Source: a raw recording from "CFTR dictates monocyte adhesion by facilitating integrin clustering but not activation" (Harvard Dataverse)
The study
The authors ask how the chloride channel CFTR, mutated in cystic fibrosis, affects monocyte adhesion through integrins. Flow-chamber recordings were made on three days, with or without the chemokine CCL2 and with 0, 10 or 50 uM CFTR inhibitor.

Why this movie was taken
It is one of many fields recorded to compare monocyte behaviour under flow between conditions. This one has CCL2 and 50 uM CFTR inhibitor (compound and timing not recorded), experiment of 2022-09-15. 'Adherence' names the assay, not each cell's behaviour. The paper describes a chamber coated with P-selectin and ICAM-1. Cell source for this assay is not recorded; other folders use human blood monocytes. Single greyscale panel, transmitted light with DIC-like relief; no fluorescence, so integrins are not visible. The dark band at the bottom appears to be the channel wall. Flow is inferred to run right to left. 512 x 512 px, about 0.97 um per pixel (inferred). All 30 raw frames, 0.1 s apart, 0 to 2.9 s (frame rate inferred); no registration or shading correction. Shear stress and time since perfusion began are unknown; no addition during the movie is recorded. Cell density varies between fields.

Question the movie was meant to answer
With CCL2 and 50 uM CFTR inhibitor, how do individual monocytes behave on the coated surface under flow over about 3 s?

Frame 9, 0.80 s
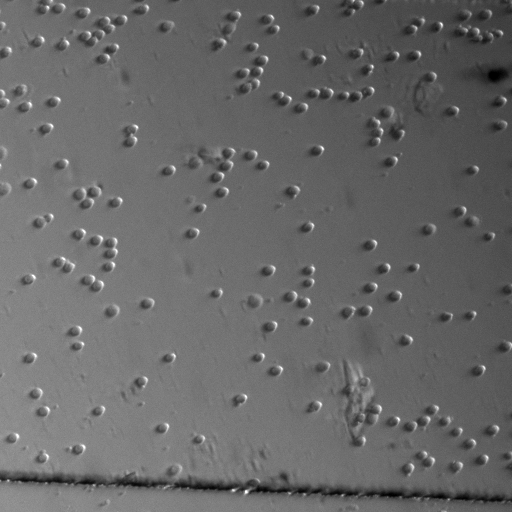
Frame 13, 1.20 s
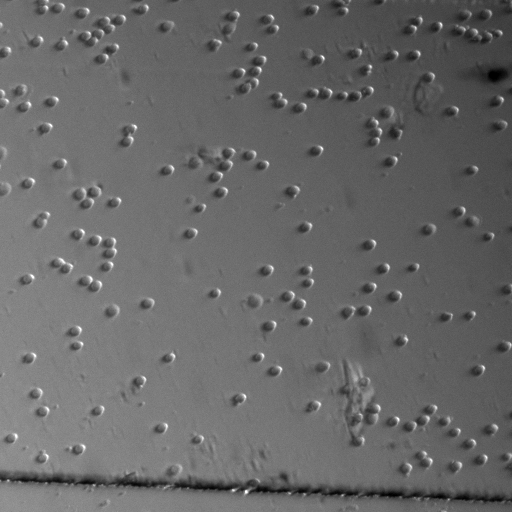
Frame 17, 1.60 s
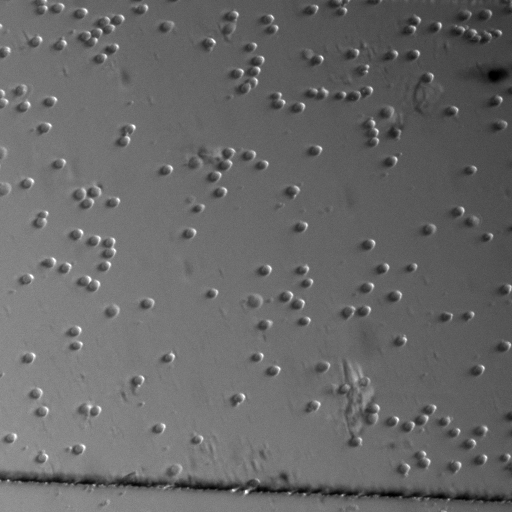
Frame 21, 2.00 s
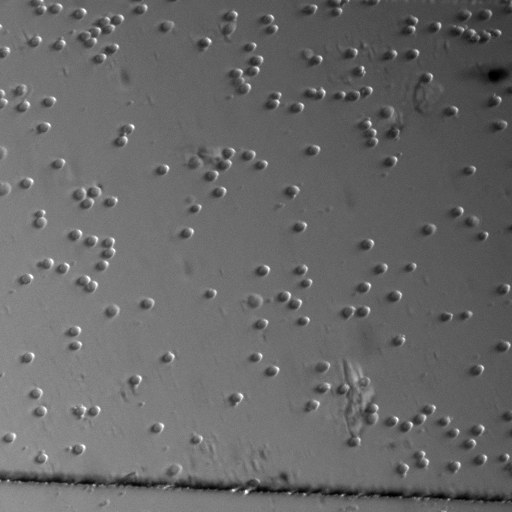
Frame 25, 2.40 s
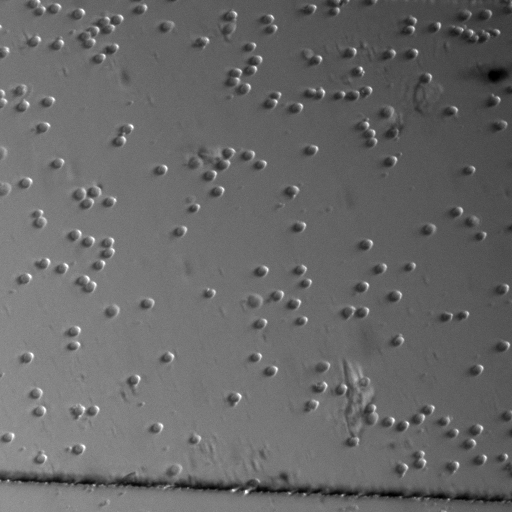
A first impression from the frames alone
Both captures from free flow end just past an already attached monocyte. Frames: one cell leaves the debris during 1.40 s, streaks downstream, and a knobbly cell is held just ahead of a creeping monocyte by 1.60 s; that monocyte lurches about 2 µm. A second cell streaks in at 1.50 s, its path bends around a cell at the debris edge, and it is held just downstream of it by 1.70 s. Established: leukocytes can tether secondarily to adherent leukocytes through L-selectin and PSGL-1. Inference: the lurch fits a mechanical collision or tether that transferred load, so attached cells may act as capture sites that work despite CFTR inhibitor. Only two events were seen, and local flow disturbance could explain both.

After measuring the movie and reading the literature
Flowing monocytes get caught just behind attached monocytes
In two movies, all five monocytes or clumps that were carried in and held stopped right behind a monocyte already on the surface, as expected from a long-known way that white blood cells catch each other, although the bond itself was not tested.

The tests that would identify the mechanism, blocking L-selectin or PSGL-1 and using inert obstacles, cannot be run on these movies. A null limited to each cell's own lane was not run. Two tests came out against a strong reading: standing pairs are not flow-aligned, and only 2 of 4 measured upstream anchors lurch.

The observation itself is sound. Most monocytes here creep at a median of about 2 µm/s, while free cells appear as streaks. In this movie 2 of 2 captures from free flow end just past an attached monocyte. One cell slips out of the debris, a streak crosses in frame 16, and a cell is held 13 px downstream of a creeping monocyte at frame 17. Another arrives in the same frame past a cell on the debris edge, is linked to it at frame 18, then slides away and settles. The first anchor jumps 2.6 px in the capture frame, against steps of 0-0.4 px otherwise; the second does not.

A detector run on six movies found three more events in CCL2 + 50 µM field 2. Together, 5 of 5 hand-checked events have an attached cell just upstream and 0 of 5 just downstream, where random positions have one upstream 13-19% of the time. The raw detector counts are weaker: 5 of 7 without hops, 7 of 12 with hops. One field 2 event is a short transfer of 65 px. Field 1 has further examples but is too crowded to count cleanly. The two inhibitor-free movies show only leapfrogs, so nothing can be said about CFTR.

The frames are single raw exposures without projection or averaging, and arrivals are visible in them directly, so processing did not create the events. The view is from above: height is not resolved, so contact is inferred from position. Three-second excerpts give few events and no capture rate. Several streaks cross without arrest.

The best reading is secondary capture, about 65%: collision, brief holding behind the attached cell, then attachment to the coating. Capture by hydrodynamic shelter alone, about 30%, predicts the same downstream position and is described for tumour cells behind neutrophils (PMC3281875). The capture geometry is seen; the bond, the cause of the lurch and CFTR dependence are untested.

The nearest opened paper, PMC6527602, already describes monocyte secondary tethering through L-selectin and PSGL-1, citing a 1998 study on P-selectin. What may be left is the size of the anchor's step, in 2 cells. The source paper could not be opened, and the record does not mention this.

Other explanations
1. Hydrodynamic capture with no cell-cell bond (about 30% as the sole cause): the collision slows the cell, drag is lower in the lee, and substrate P-selectin binds it. For: PMC3281875 describes capture downstream, not upstream or lateral, of an adherent neutrophil. Weakly against: visible link at frame 18, the clump held for three frames, 2 anchor lurches; a collision without a bond could also cause a lurch. Not separable here.
2. Chance landing beside cells (about 4%). Against: 5 of 5 upstream, 0 of 5 downstream, null 13-19%. For: the lane null was not run. In crowded field 1 the null is 39% upstream and 38% downstream; high-change arrivals are 31 of 42 upstream and 15 of 42 downstream, and those without a hop 11 of 15 and 7 of 15, with many leapfrogs and tracker breaks.
3. Artefact (about 1%). Arrivals are visible in single raw frames.
4. The lurch as an unrelated rear-tether break, as in the microjumps of PMC4928115. Timing at the capture frame in two movies speaks against coincidence, but a collision could itself break a tether.

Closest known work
NEAREST OPENED: PMC6527602, a review stating that L-selectin/PSGL-1 interactions in trans are responsible for monocyte adhesion by secondary tethering and rolling on already adherent leukocytes. It cites Lim et al. 1998 J Immunol 161:2501, on PSGL-1-mediated secondary capture in human monocyte adhesion to P-selectin under flow (title seen in the reference list; not opened). Same: capture of flowing monocytes by adherent ones, on P-selectin. Differs: ICAM-1, CCL2 and CFTR inhibitor here; no molecular test here.
PMC3281875 (opened): tumour cells captured on the downstream side of an adherent neutrophil, with reduced drag as explanation. Same geometry, other cells.
PMC4928115 (opened): microjumps of rolling neutrophils when a load-bearing tether breaks. Resembles the anchor's step; not linked there to a collision.
PMC4569560 (not opened; seen): model of tumour cell adhesion to adherent neutrophils.
PMC5820395 (opened): no match for secondary-capture terms.
LEFT AS NEW: only the measured anchor steps (2 of 4), not searched for exhaustively.

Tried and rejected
- Footprint in standing pairs: not flow-aligned (31-47% along flow at 8-20 px, against 43-55% at 25-45 px) and g(r) 0.82-1.59, below 1 in three of six movies. Against lasting strings.
- Load transfer as a rule: rejected. No lurch in the debris-edge cell (0 px) or the field 2 cell at (121,281) (-0.3 px). In the third field 2 event only a side neighbour was measured, without a lurch and at correlation down to 0.73; its upstream neighbour was not measured and shows no obvious jump by eye.
- The third field 2 event covers only 65 px between frames 16 and 18, so it may be a long hop rather than free flow. Without it the count is 4 of 4.
- Other movies, automatic: field 7 has 4 of 6 arrivals upstream and 2 of 6 downstream; NA field 6 and CCL2 field 7 have 1 of 1 each, both with cells on both sides, and are leapfrogs.
- Whole-cell tracking of the lurch was contaminated by the newcomer and replaced.
- Drift check on the wall strip returned exactly 0 in every frame, which may reflect fixed pattern; the small steps of neighbouring cells are better evidence of stability.
- Treatment comparison: too few events.
- Lane-conditional null: not run.

